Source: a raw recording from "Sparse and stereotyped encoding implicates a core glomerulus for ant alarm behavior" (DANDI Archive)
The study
The authors image odour-evoked calcium signals in the antennal lobe, the brain's first smell centre, of living clonal raider ants (Ooceraea biroi). They ask how alarm pheromones are represented across its glomeruli, and how alike this is between individuals. Ants received alarm pheromones, general odorants or paraffin oil (negative control).

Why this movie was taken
It is one of many single-odour trials, not chosen for what it shows. A transgenic worker, 97-104 days into adulthood, expresses GCaMP6s in olfactory sensory neurons (ObirOrco-QF2, 15xQUAS-GCaMP6s), whose axons end in the glomeruli; brighter means higher calcium. The alarm pheromone 4-methyl-3-heptanone (3%) is given from 2.3 to 7.3 s. Right antennal lobe; up is lateral, right anterior, though the picture may be rotated or mirrored. Left panel: fluorescence, dim planes brightened. Right panel: largest dF/F among planes against the first two volumes, black (0% or less) to white (+154%); falls are not shown, and movement or depth drift can cause speckle, patches or bright edges. Maximum projection of 8 of 33 planes, 35-140 µm deep, so depth is lost. 40 volumes, about 1.2 s apart, 0-47.18 s; 0.385 µm per pixel. Sideways movement was corrected per plane; bleaching was not.

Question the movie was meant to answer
Does calcium in the antennal lobe change when this odour is given, and if so where, when and for how long?

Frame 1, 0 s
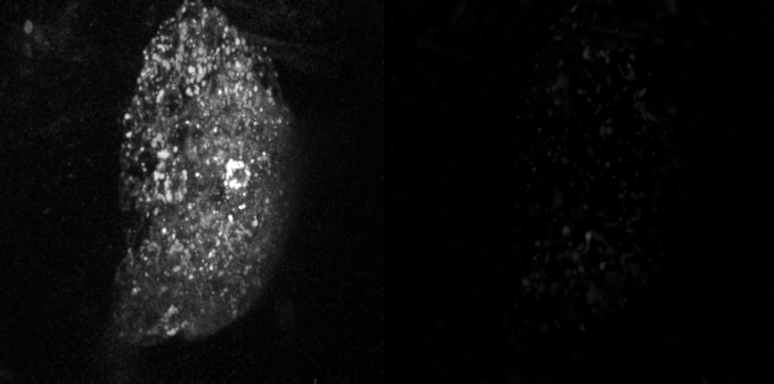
The antennal lobe is at rest, before odour arrives, with its sensory axons loaded with GCaMP6s. Each olfactory sensory neuron sits in the antenna and sends an axon here; in insects, axons bearing the same receptor generally converge on one glomerulus, where they synapse onto projection neurons and local interneurons. The clonal raider ant has around 500 glomeruli, a large array linked to its expanded odorant receptor family. Odour opens receptor-Orco channels, spikes travel to the axon terminals, and calcium enters there, so GCaMP6s reports the sensory input to each glomerulus rather than the lobe's output. The trial asks which of these input channels 4-methyl-3-heptanone recruits: a few dedicated glomeruli, a broad set, or none.

The lobe is densely filled with labelled axons, seen as diffuse neuropil studded with bright puncta and one conspicuous ring of puncta. This resting brightness probably combines reporter abundance, axon packing and basal calcium, with some puncta perhaps being reporter aggregates, so the ring is not evidence of activity. The dF/F map holds only faint, scattered speckle and no glomerulus-sized patch. Because this volume helps define the baseline, that near-zero map sets the noise level and cannot by itself rule out steady spontaneous firing.

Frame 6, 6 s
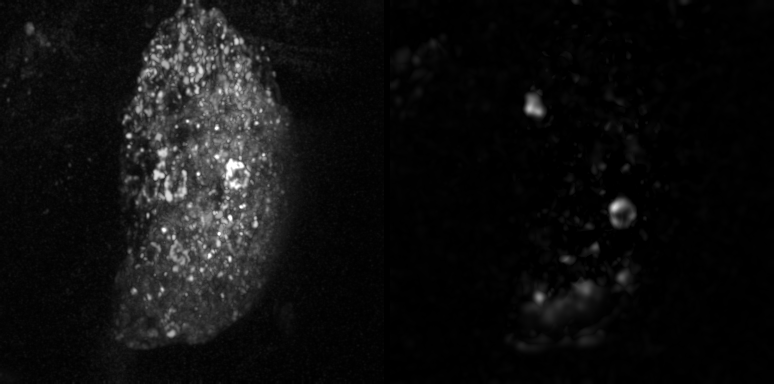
Two glomeruli are now receiving strong sensory input while the odour is on. One is a compact patch near the lobe's lateral, probably posterior, edge. The other is a ring just medial to the bright resting ring and distinct from it. Both are faint at about 5 s and clear by 6 s, while most of the lobe stays near baseline. This sparse pattern suggests that only a few receptor types respond well to 4-methyl-3-heptanone. The ring shape fits axon terminals filling a glomerulus's outer shell, as in other insects.

The lag of over 2 s from nominal odour onset probably combines odour travel, receptor activation and slow GCaMP6s kinetics. A small medial spot appears at 5 s and persists, so it may be a third, weaker input. The diffuse medial patch is less certain: it arose abruptly around 2 s with widespread speckle and an edge crescent, suggesting tissue movement or depth drift. One trial cannot yet establish odour specificity.

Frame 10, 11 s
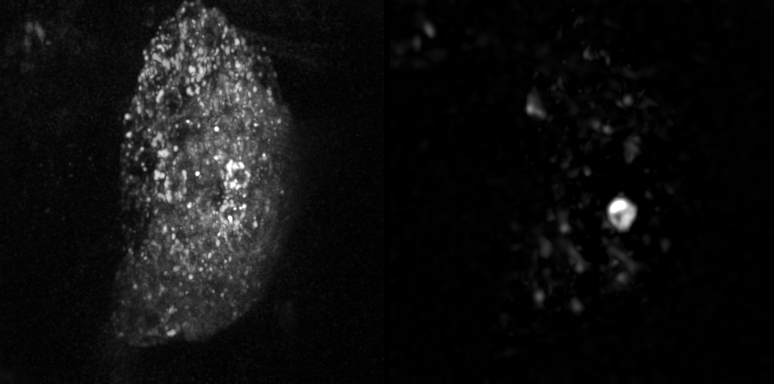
The glomerulus medial to the resting ring keeps gaining calcium through the end of the odour pulse and stays high afterwards. Its signal rises steeply between 6 and 8 s, then holds to 11 s, nearly 4 s after nominal offset. Its outline also emerges in raw fluorescence, supporting real calcium entry. The shell remains stronger than the core, and one flank reaches the map's ceiling, so terminals there may be denser or more strongly driven.

The lateral glomerulus behaves differently: its signal holds until about 8 s and weakens by 11 s. Its receptors may bind this ketone less tightly or adapt sooner, or local interneurons may inhibit its terminals. Lingering odour, sustained firing and slow GCaMP6s decay could all prolong the stronger response.

The diffuse medial patch fades as new speckle and streaks appear and the raw texture shifts by 11 s, favouring tissue movement or depth drift, which could also exaggerate the lateral decline. The small medial spot dims too, weakening its case as a third input.

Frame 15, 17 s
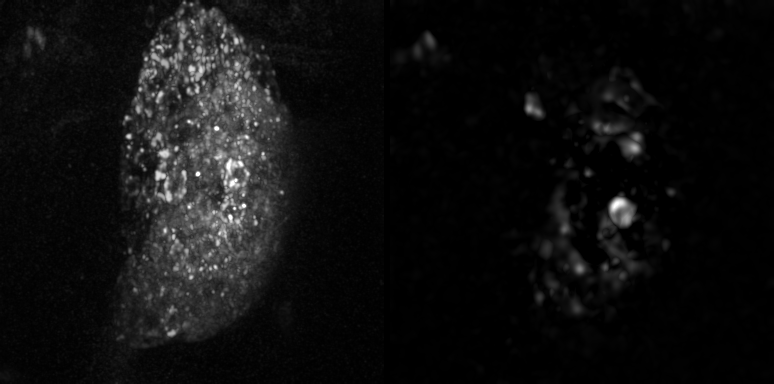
The glomerulus medial to the resting ring still holds high calcium almost 10 s after nominal odour offset, but its signal is starting to fall. It stays at or near the map's ceiling through 13 s, then dims modestly by 15 to 17 s as its brighter shell stands out again from the core. So slow a decline probably outlasts GCaMP6s decay alone, favouring lingering odour or continued firing of its sensory axons.

The lateral glomerulus fades to a thin, distorted edge by 13 s, is compact and brighter at 15 s, weakens at 16 s and returns at 17 s. These reversals accompany shifts in raw texture and lobe-wide patches, so much of its swing is tissue movement or depth drift. Yet between 8 and 15 s, when the tissue lies in closely similar positions, its mean dF/F falls from about 73% to 50%, so its input is probably declining too. Adaptation, local inhibition or clearing odour could each cause that.

A patch just lateral to the resting ring is near baseline at 8 s but reaches about 33% dF/F at 15 s in that similar position, and brightens further by 17 s. A repeat of this odour in the same ant gives a round, glomerulus-sized rise at the same place, so a weak, slow input is plausible, though drift could exaggerate it.

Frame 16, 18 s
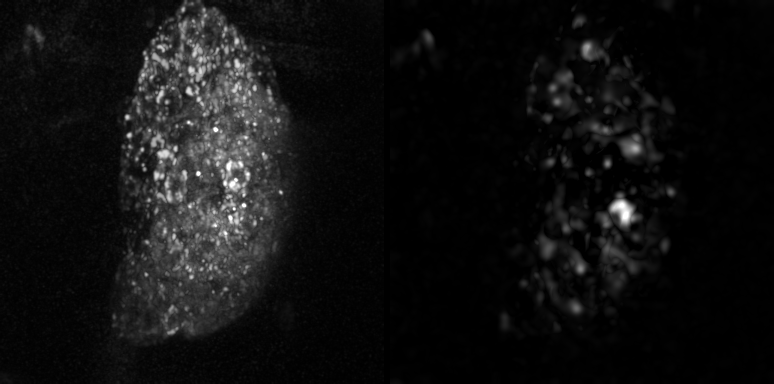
The brain probably moved during this volume, so little of the change can be read as new sensory input. Faint patches and edge streaks appear across almost the whole lobe within about 1 s, while the raw puncta rearrange and the lobe's outline shifts. Odour-driven axons would be expected to brighten whole glomeruli, not trace the lobe's margin. Muscle contraction or pulsing haemolymph could displace the tissue this way. The round spot near the lobe's lateral tip arises in the same volume, so it is not yet evidence of a newly recruited glomerulus.

The glomerulus medial to the resting ring stays high in calcium, now nearly 11 s after nominal offset. It returns to the map's ceiling but loses its neat shell, so its brightening is probably movement too, and the decline I described by 17 s is now less certain. The lateral glomerulus vanishes abruptly, which again fits displacement better than calcium clearance. The patch lateral to the resting ring keeps its position and brightness, so it is more than single-volume jitter, though sustained drift could still explain it.

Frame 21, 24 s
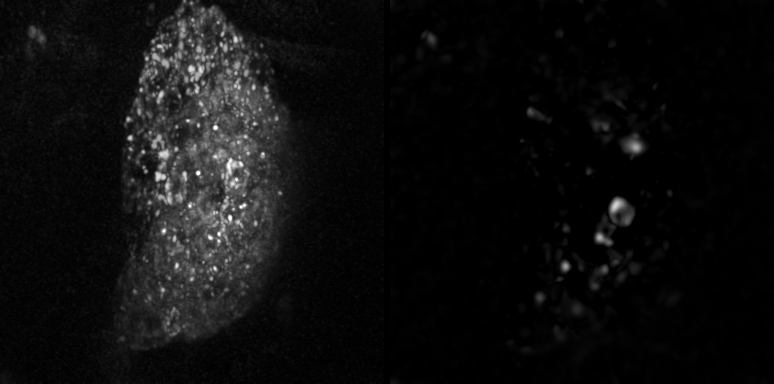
The tissue settles back toward its earlier position, and the strongly driven glomerulus medial to the resting ring reappears as a neat shell, still high in calcium almost 17 s after nominal odour offset. It now sits below the map's ceiling, which supports the slow decline I had begun to doubt. Lingering odour or continued axon firing remains the likeliest cause.

The displacement I described at 18 s was not momentary: the lobe-wide patches persist to 23 s, then collapse within one volume as the raw puncta rearrange. Calcium should not clear from so many glomeruli that abruptly. The round spot near the lateral tip vanishes with them, so it was probably never an input.

The patch lateral to the resting ring survives this return, making a delayed or slow input more plausible, though residual depth drift could still produce it. Only a faint streak marks the lateral glomerulus's region, too little to time its decay.

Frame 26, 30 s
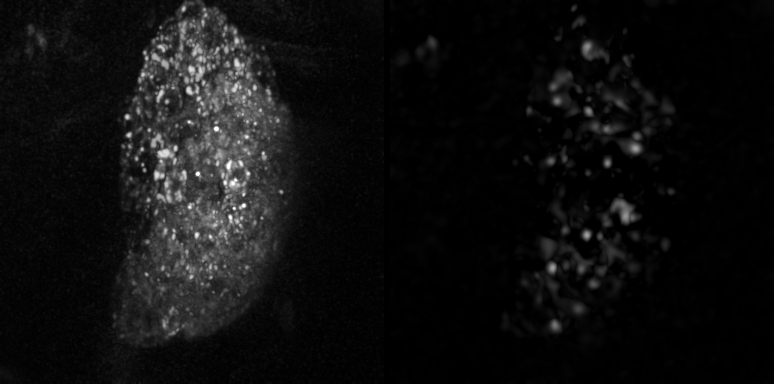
The strongly driven glomerulus medial to the resting ring still holds raised calcium about 21 s after nominal odour offset, although it has partly recovered. The shell is neat at 24-25 s, distorts at 27 s as patches spread across the lobe, returns at 28 s, and breaks up again by 30 s. Calcium is unlikely to reshape a glomerulus and return it this quickly; muscle contraction or haemolymph pulsing probably moves the tissue. The shells at 25 and 28 s barely differ, but both average about 45-48% dF/F, half of the 95% at 15 s when the tissue lay in a similar position. Raw fluorescence has lost more than half of its odour-driven rise too, so the input or its calcium is fading slowly.

A compact patch near the lateral glomerulus's site strengthens at 25 and 28 s, just when the shell is neat, then nearly vanishes by 30 s. That input may also persist, though edge displacement could mimic it. The patch lateral to the resting ring swings with movement, brighter at 27 s, but at 25 and 28 s it stands near 30-34% dF/F, close to its value at 15 s. A lasting weak input or a sustained drift could both hold it there.

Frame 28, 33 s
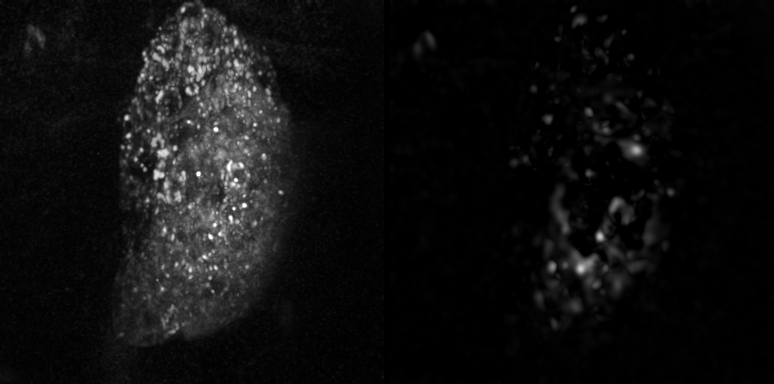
The strongly driven glomerulus medial to the resting ring probably still holds raised calcium nearly 26 s after nominal odour offset, although its shell is incomplete. Its terminals form an irregular clump at 30 and 31 s, then an open arch by 33 s. The arch is dimmer than the earlier neat shell, but calcium may be falling or the glomerulus may simply have moved partly out of the sampled planes.

The brain keeps moving. Patches over the lateral half, including the round spot near the tip, fade together between 31 and 33 s as the raw puncta rearrange. Meanwhile a medial patch brightens abruptly at 31 s and persists, with bands flanking the driven glomerulus on both sides by 33 s. Tissue displacement explains this better than new odour input so late.

The patch lateral to the resting ring stays bright as its neighbours fade, so a slow input remains possible, but its earlier swings with movement still argue for caution. The lateral glomerulus shows no clear signal.

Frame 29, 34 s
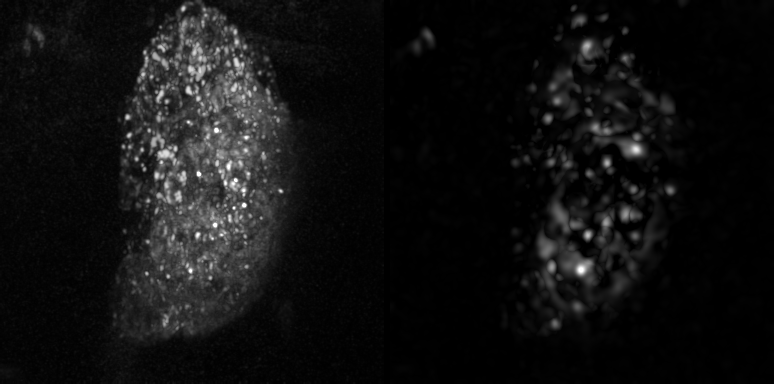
The brain has probably shifted again, so new patches in this volume say little about odour-driven calcium. Within about 1 s, patches and bright puncta reappear across the lateral half and margins of the lobe as the raw puncta rearrange and the medial outline shifts. The round spot near the lateral tip returns with them. Its repeated appearance with lobe-wide disturbance suggests that tissue moves in and out of the sampled planes, and further weakens any case for it as an input.

The strongly driven glomerulus medial to the resting ring loses its open arch and breaks into separate clumps. The tissue closely resembles its displaced position of 21-23 s, which allows a comparison: raw fluorescence at the glomerulus was then about a third above rest relative to the lobe, and is now only about 9% above. Its terminals have therefore probably lost most of their added calcium almost 27 s after nominal odour offset, though the clumps themselves cannot be told from displaced neighbours.

The patch lateral to the resting ring holds its place and brightens slightly with its surroundings. A slow input remains possible, but this shared rise adds no support for it.

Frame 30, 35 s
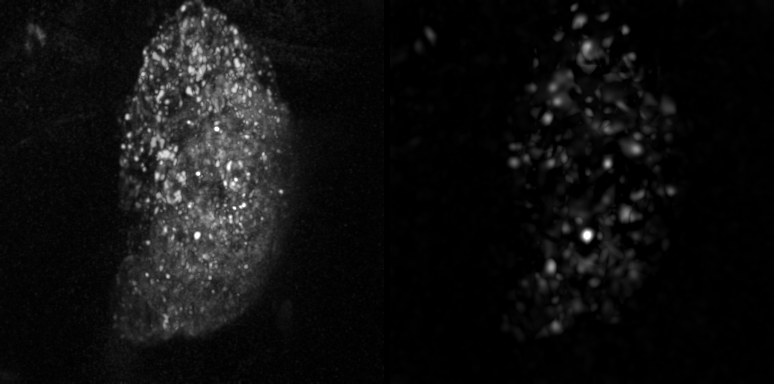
The brain probably shifts again, moving tissue through the sampled planes rather than receiving new odour input. Within about 1 s, the broad medial patches and marginal bands fade together, while the raw puncta rearrange. Calcium would hardly clear from so much of the lobe that abruptly.

A new spot medial to the driven glomerulus reaches the map's ceiling, but it is punctum-sized and coincides with a bright punctum in raw fluorescence. An equally compact medial spot disappears in the same volume. Reporter aggregates or dense axon clusters moving in and out of plane explain this exchange better than a glomerulus being recruited 28 s after odour offset.

At the driven glomerulus, a paired clump on one flank and a small crescent remain, and raw fluorescence is still slightly above rest, so its terminals may hold some calcium, but no shell separates it from surrounding speckle. The patch lateral to the resting ring shrinks and dims along with the lobe-wide patches, so its brightness here depends on tissue position, which neither supports nor excludes a weak input.

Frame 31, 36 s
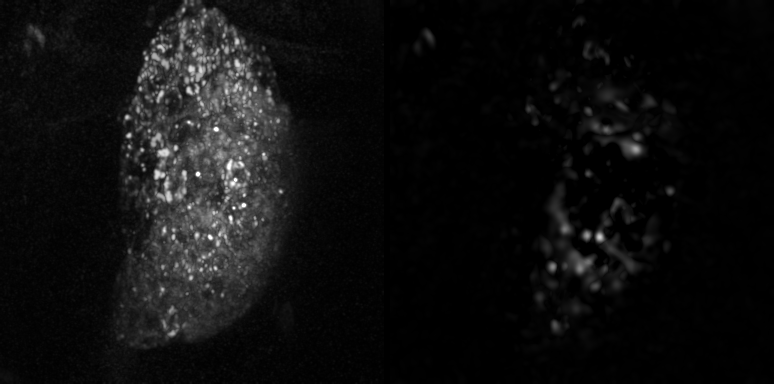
The brain appears to settle back near the position it held at 33 s, and the driven glomerulus medial to the resting ring again shows a faint open arch where separate clumps lay a second earlier. Its terminals probably still hold a little calcium about 29 s after nominal odour offset. The arch is far dimmer than the early shell, and raw fluorescence at the glomerulus is within about 6% of rest relative to the lobe, which fits slow clearance. Part of the dimming could still come from tissue lying outside the sampled planes.

The lateral half's scattered spots mostly vanish within one volume as the raw puncta rearrange, while bands reappear on both sides of the glomerulus, as at 33 s. The medial spot at the map's ceiling gives way to two dimmer spots, supporting a moving punctum rather than a recruited input.

The patch lateral to the resting ring stays bright and broadens as its lateral neighbours fade. A slow input remains possible, but a recurring tissue position could produce the same pattern.

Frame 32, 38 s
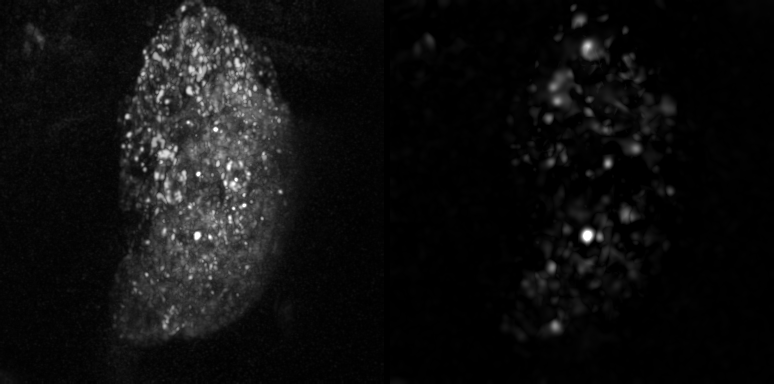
The brain probably swings back to the position it held at 35 s, so this volume shows tissue moving rather than new sensory input. The punctum medial to the driven glomerulus returns to the map's ceiling and again matches a bright raw punctum, while both flanking bands vanish and spots return across the lateral half, including the one near the tip. A recruited glomerulus would not be expected to switch on and off in step with these. The lobe seems to move between recurring positions, as pulsing haemolymph or repeated muscle contraction could cause; at one volume per 1.2 s, the true rhythm may be faster.

The driven glomerulus loses its arch and again shows a paired clump on one flank. Raw fluorescence there is only about 5% above rest, so its terminals retain little calcium about 30 s after nominal odour offset. The patch lateral to the resting ring shrinks and dims, as at 35 s, so movement sets much of its brightness and this volume cannot decide whether a weak input lies beneath.

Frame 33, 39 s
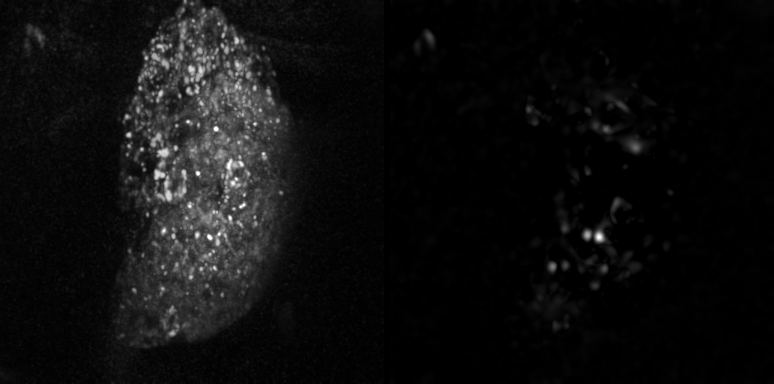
The driven glomerulus medial to the resting ring is now near the end of its recovery. The brain swings back to the position it held at 36 s and the faint open arch returns, so its terminals probably still hold a little calcium about 32 s after nominal odour offset. In broadly similar tissue positions its shell averaged about 95% dF/F at 15 s and 45-48% at 25-28 s, and is now about 11%, while raw fluorescence is within a few per cent of rest. Such a gradual fall, seen at returning positions, fits calcium clearing better than displacement alone.

The lateral half's patches, including the spot near the tip, vanish within one volume as the raw puncta rearrange. Medially, the bright punctum dims while its close neighbour brightens, both staying in place. Such an exchange fits two reporter-rich structures at different depths, so the motion is probably largely axial, which per-plane sideways correction cannot remove.

The patch lateral to the resting ring keeps its place and much of its brightness through this swing, at about 30% dF/F, close to its level at 28 s. A faint oval outline lateral to it also persists and stands out as its surroundings clear. Either could be a weak, slow input, but displaced glomerular edges remain possible.

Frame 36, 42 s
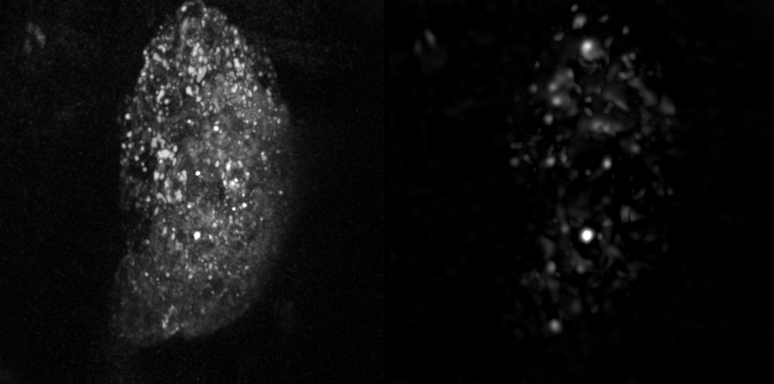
The driven glomerulus medial to the resting ring has returned close to its resting calcium. Its arch is gone by 40 s, and from 40 to 42 s its raw fluorescence relative to the lobe is back at the starting level, about 33-35 s after nominal odour offset. The level is the same on both sides of a tissue shift, so the small clump at 41 s and the paired clump at 42 s probably owe more to movement than to retained calcium, although sustained depth drift could hide a little.

The brain shifts again, largely in depth, so the late burst of patches is not a renewed odour response. The lobe changes modestly to 41 s, then patches fill its lateral half and margins within one volume as raw puncta rearrange; the spot near the tip returns with them. Medially, two neighbouring puncta are similarly bright at 40 and 41 s, then one reaches the map's ceiling as the other vanishes, as if the tissue passed through an intermediate depth.

A compact patch reappears at the lateral glomerulus's site at 41 s, at about 20% dF/F, and is lost in the shift a volume later; weak input may linger there, or an edge may have moved. The patch lateral to the resting ring dims while its surroundings brighten. The oval beyond it persists, so a weak, slow input remains possible there alongside drift.

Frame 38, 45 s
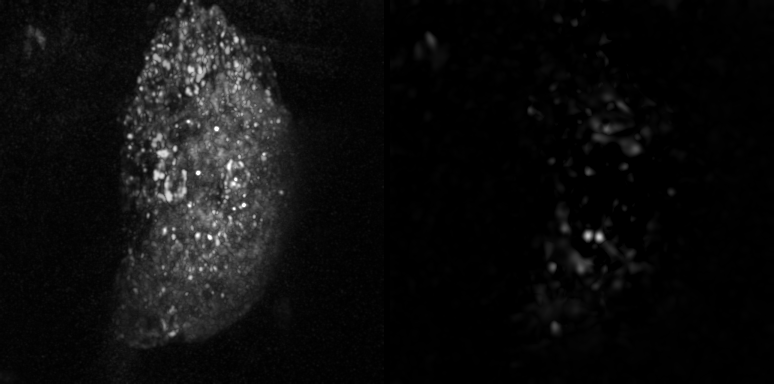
The driven glomerulus stays near resting calcium while the brain pauses in its displaced position, then swings back to an intermediate depth. Its paired clump weakens by 44 s and only faint specks remain at 45 s, almost 38 s after nominal odour offset. The shell region averages about 2% dF/F, against about 45% at 28 s in a similar tissue position, and raw fluorescence matches its starting level relative to the lobe. Recovery therefore appears essentially complete, though slow depth drift may have contributed some of the fall.

Nothing suggests renewed odour input. The lateral half's patches and the spot near the tip barely change to 44 s, then vanish within one volume as the raw puncta rearrange. Medially, one punctum at the map's ceiling gives way to an evenly bright pair, matching the state at 40 and 41 s.

The patch lateral to the resting ring brightens as its surroundings clear, again following tissue position. The oval beyond it persists, though its medial border dims, so a weak, slow input there remains possible alongside sustained drift.

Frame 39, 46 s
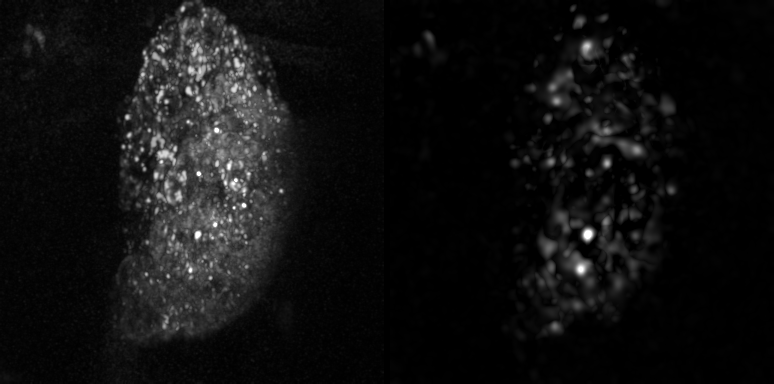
The brain probably swings back toward the displaced position of 42-44 s, so this is again tissue moving rather than sensory input. Patches and the spot near the tip return across the lateral half within one volume as the raw puncta rearrange. Medially, the evenly bright pair gives way to a single punctum at the map's ceiling, with a second bright spot beyond it, as expected if reporter-rich structures move through depth.

At the driven glomerulus, a small paired clump and crescent reappear on one flank, without a shell. Raw fluorescence there does not rise with them: it stays at the resting level relative to the lobe, whereas at 21-23 s, in a similar displaced position, it was about a third above rest. The clumps are therefore probably displaced tissue, and the terminals remain near resting calcium almost 39 s after nominal odour offset.

The patch lateral to the resting ring persists as a more continuous band, while the oval beyond it blends into its surroundings. Neither gains support as a slow input from this volume.

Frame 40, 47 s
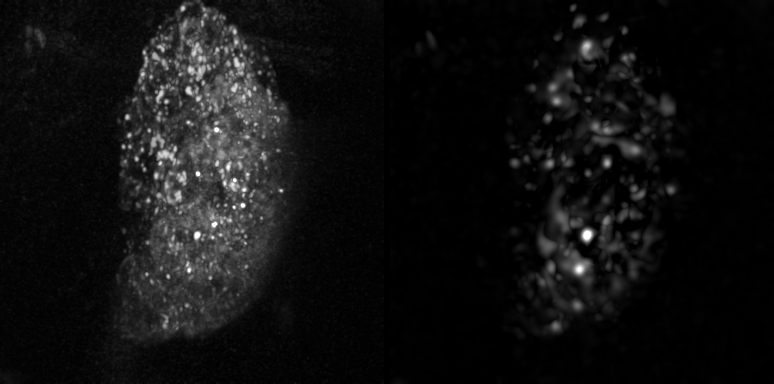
The brain largely rests in its displaced position as the recording ends, with no sign of new sensory input. The lateral half's patches, the spot near the tip and the medial punctum at the map's ceiling all stay in place. One flanking band lengthens slightly while the opposite one dims, more like a small residual tissue shift than calcium entering terminals.

At the driven glomerulus, the paired clump persists and the small crescent brightens slightly, but no shell re-forms and raw fluorescence stays at its resting level relative to the lobe. It has been there since about 40 s in both tissue positions, so its terminals have probably recovered. The patch lateral to the resting ring dims a little and remains unproven as an input.

Overall, this trial supports a sparse response: one glomerulus clearly recruited by 6 s, at about half its peak signal by 24 s and near rest from about 40 s, and a second, lateral one probably recruited but hard to time. Later lobe-wide changes mostly report movement. This trial alone cannot establish specificity.

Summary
Olfactory sensory neurons carry odour signals from the antenna to glomeruli, where GCaMP6s reports calcium in their axons, so this movie shows input to the lobe. At 0 s the lobe is near baseline. From about 5 s, clearly by 6 s, 4-methyl-3-heptanone recruits one glomerulus medial to the resting ring and probably a second near the lateral edge. Most other glomeruli show no convincing rise.

The medial one rises steeply from 6 to 8 s and stays near the map's ceiling to 13 s, with raw fluorescence about 47% above rest relative to the lobe. It then fades slowly: about half of that rise remains at 24 s, weak arches are left at 33, 36 and 39 s, and it is near rest from about 40 s. The lateral one weakens by 11 s and returns faintly at 15, 28 and 41 s, but movement makes its decay hard to time.

From 18 s the brain repeatedly shifts, probably largely in depth, and patches appear and vanish together across the lobe (34, 38 and 47 s). The recovery is seen in both of the positions the tissue returns to, so movement alone does not explain it.

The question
The movie answers largely yes. Calcium changes: one glomerulus medial to the resting ring is clearly activated, starting at about 5-6 s, strongest around 8-13 s, still raised at 28 s and near its resting level from about 40 s, some 33 s after nominal offset. A lateral glomerulus probably responds from 5 s and declines after 8 s. Sustained depth drift could have speeded the apparent recovery.

Weak or late responses elsewhere cannot be excluded; the best candidate is the patch lateral to the resting ring. A repeat of this odour in the same ant shows the medial and lateral glomeruli again and a round rise at that patch, and the lateral site stays quiet when that ant receives 4-methyl-3-heptanol. Two other ants also respond sparsely, though their glomeruli were not matched to these. Sparse activation agrees with published work, where this ketone drove a median of two responding glomeruli in two-month-old workers, out of about 500 (PMC11265976).

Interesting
1. The driven glomerulus brightens more in its shell than its core (6-11 s, again at 24 s). Sensory terminals may concentrate in the shell, leaving the core to other neurites. I am moderately confident of the pattern, less of its cause. Single-plane imaging with a membrane label and synaptic staining would test it.

2. The input outlasts the odour pulse by at least 20 s, falling to half only about 12 s after its plateau. GCaMP6s loses its signal at roughly 1-5 per second in vitro (PMC5138832), so the indicator alone is too fast to explain this. Sustained axon firing could prolong an alarm signal, but lingering odour or slow calcium clearance is equally possible. A similarly slow fall in the repeat makes the persistence fairly certain; its cause is not. Measuring odour at the antenna with a photoionisation detector while recording antennal spikes would separate these.

3. The brain seems to alternate between recurring positions: puncta and patches exchange together, and the resting ring breaks into separate puncta at 34 and 47 s but is more continuous at 39 s. Muscle contraction or haemolymph pulsing could cause this. I am fairly confident of movement, but a link to alarm is only a guess, since similar lobe-wide patches appear in the same ant's other trials, even before odour takes effect. Faster imaging with a calcium-insensitive label, muscle recordings and paraffin-oil trials would test it.

